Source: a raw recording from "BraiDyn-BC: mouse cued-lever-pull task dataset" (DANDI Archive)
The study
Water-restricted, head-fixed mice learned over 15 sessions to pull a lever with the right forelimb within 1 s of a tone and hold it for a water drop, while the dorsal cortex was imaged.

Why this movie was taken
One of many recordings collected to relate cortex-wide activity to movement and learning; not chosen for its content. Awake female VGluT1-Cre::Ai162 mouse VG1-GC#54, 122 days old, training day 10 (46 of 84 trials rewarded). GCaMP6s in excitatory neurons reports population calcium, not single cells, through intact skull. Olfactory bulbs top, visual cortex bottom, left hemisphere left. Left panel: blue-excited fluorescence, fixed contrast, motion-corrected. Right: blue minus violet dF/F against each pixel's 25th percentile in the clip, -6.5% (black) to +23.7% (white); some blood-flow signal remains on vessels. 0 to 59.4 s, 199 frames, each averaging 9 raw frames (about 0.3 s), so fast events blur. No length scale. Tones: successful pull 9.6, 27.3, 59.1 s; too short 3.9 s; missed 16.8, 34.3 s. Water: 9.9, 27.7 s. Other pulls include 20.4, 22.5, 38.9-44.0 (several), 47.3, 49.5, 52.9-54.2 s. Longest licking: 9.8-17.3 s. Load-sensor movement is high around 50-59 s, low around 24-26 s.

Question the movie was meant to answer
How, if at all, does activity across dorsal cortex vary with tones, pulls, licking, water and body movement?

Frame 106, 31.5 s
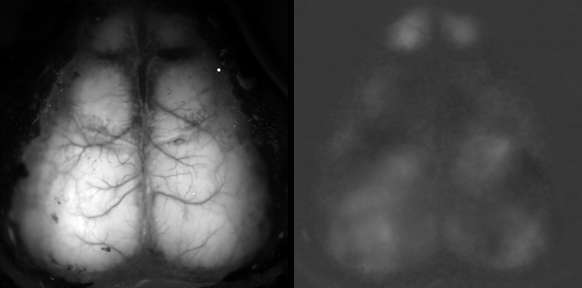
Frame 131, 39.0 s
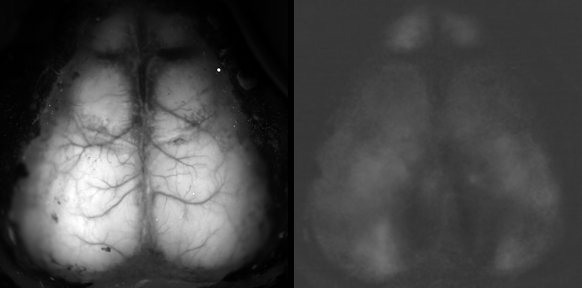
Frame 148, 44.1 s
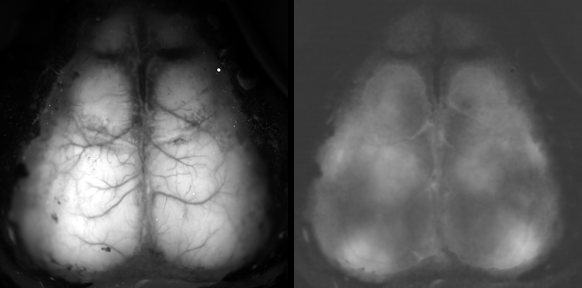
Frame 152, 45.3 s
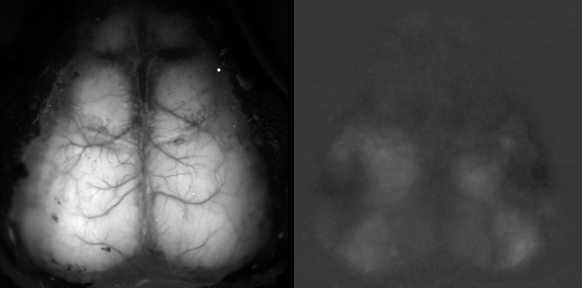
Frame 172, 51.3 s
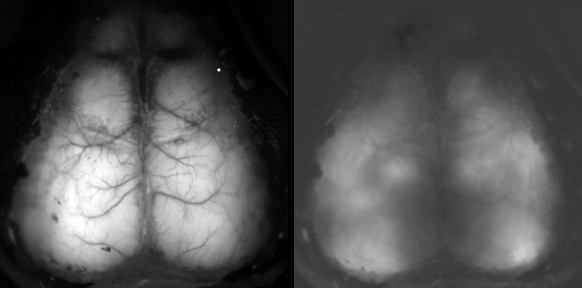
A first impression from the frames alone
A compact right spot, mirroring the left forelimb focus, appears after and between right-paw pulls. Seen: a small right spot stands at nearly the same place at 30.3, 31.5, about 32.1, 40.5, 45.3 and faintly at 45.6 s, when its surroundings are weak or suppressed. It lies about as far from the midline as the left focus seen at 21.9, 23.7-24.0 and 28.8 s. The notes mentioned the right spot once, at 45.3 s, but not its recurrence or match. The left focus clusters around pulls; the right spot shows mainly after or between them. Inference: the two forelimb representations may be recruited separately, with the right spot reporting left-paw support, regrasping or grooming. It could also be delayed callosal recruitment, or a small patch with unusual vessel contrast.

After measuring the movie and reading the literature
Right limb-area spot, weakly separate from right-paw pulls
In a mouse pulling a lever with its right paw, a small patch in the right half of the brain, perhaps the left-paw area, was detected during only 1 of 13 pulls, against 5 of 13 for a patch on the left, but that deficit is within chance, leans on one episode and was not consistent in other recordings.

The tests that would settle this, regression on tracked paws and a violet-channel control, could not be run, and two tests that could be run went against the first reader: the mirror match is ordinary and the post-pull timing is not significant.

The mouse pulls a lever with its right paw, its left paw facing a fixed pawrest. A left focus at the edge of the limb area follows the pulls. A compact right patch also exists, at the listed frames, with surround-subtracted variation just above the 95th percentile of random sites. It shifts by about 10 pixels between episodes. It misses the mirror of the left focus by 7.3 pixels, no closer than half of all left-hemisphere maxima come to a right partner. It lies on parenchyma beside a thin vessel; vessel, gap and global signals explain 14% of its variance and the blue channel alone shows it.

Its largest episode, 6.6-9.3 s, was missed. It falls between pulls and is followed by a drop during the rewarded pull. The right patch was detected in 1 of 13 pulls, the left in 5; the right deficit reaches p=0.055. Left minus right follows pulling (r 0.46, p 0.022), but without 6-13.5 s this weakens (0.26, p 0.077) and the right is simply unrelated to pulls. After pulls the left patch is also common, 37 of 71 frames against 23. Unsubtracted, the two sides are nearly identical (r 0.89).

Other movies do not rescue it. In the same mouse on day 7 a separation appears or vanishes with a shift of a few pixels. In #87 and #122 both sides follow pulls; #99 could not be tested. My earlier count of four repeats used regions on the edge of their search boxes and is withdrawn.

The likeliest single reading, at 0.45, is that each patch is the forepaw area opposite its paw. The source reports lever correlation of 0.49 for the right forepaw and 0.05 for the left, and mouse paw stimulation drives mainly the opposite S1. What is seen is a patch and its timing in one minute of one mouse; its identity and the left-paw cause are inferred. Shared bilateral activity seen through local contrast is close behind, at 0.35: surround subtraction contributes to the 10.5 s dip, and a one-minute excerpt with 13 pulls could produce the timing by chance.

The nearest opened paper, PMC8387156, shows the two hemispheres recruited in turn by the two paws. Little is left as new, and interest is low.

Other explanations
Shared bilateral forelimb/arousal activity, seen as separate because of local contrast: about 0.35. For: unsubtracted left and right r 0.89 here and 0.94 on day 7; #87 and #122 bilateral; the 10.5 s dip is mainly against the lateral neighbour (-8.1%) with medial contrast +1.2%. Against: at 31-32 and 48 s the right patch is a local peak while the left is weak.
Vessel or residual blood flow: about 0.12. For: adjacent vessel, vessel r 0.36, vessel-like seed map under anaesthesia. Against: peak on parenchyma, 14% of variance explained, present in blue alone. Violet not available.
Delayed callosal copy: about 0.04. Left-right lag correlation never exceeds 0.18 between -1.8 and +3.0 s.
Processing: 0.3 s averaging cannot create the patch but can blur order at pull onset. The per-pixel 25th-percentile baseline is constant per pixel, so cannot create its timing. Surround subtraction can create apparent dips and did contribute. Excerpting (one minute, 13 pulls) could give the timing by chance. Violet subtraction and display clipping at -6.5% could alter weak frames.

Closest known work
PMC8387156 (opened, passages; nearest): wide-field imaging of sequential left and right pedal presses, with activity said to pass from the motor area opposite the first paw to that opposite the second. Same principle of separate hemispheric recruitment; differs in a trained two-paw task and motor areas.
PMC3334974 (opened, passages): forepaw vibration gives localised response in opposite S1, ipsilateral only weakly; passive stimulation.
PMC10097678 (opened, passages): wide-field map of contralateral forelimb S1 during passive displacement.
PMC12307678 (opened): same dataset; left paw largely uncorrelated with lever.
PMC12871110 (opened, passages): both forepaws tracked with wide-field imaging; nothing matching in the passages read.
Left as new: only this example, an incompletely established separation in one clip.

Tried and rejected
Withdrawn on rechecking: that the right focus repeats as a place in 4 of 4 awake movies. Three ROIs in a check sat on the edge of their search box, so were not true maxima; a check replaced them. Also withdrawn: that #99 is reversed and #122 dissociated.
Mirror symmetry: no better than other maxima. Post-pull specificity: right p 0.11, left stronger. Fixed-lag copy: no. Licking: r -0.34, p 0.07 here, +0.16 day 7. Load sensor: -0.23 here, +0.34 day 7. Anaesthetised right-side stimulus as a mapper: dominated by widespread cortical change; left-site rise at 19.6 s not repeated at 48.4 s. Three filter scales left the left-minus-right result at r 0.42-0.46. No correction for multiple tests.
Could not be run: paw-tracking regression, violet-channel check, all-trial alignment.

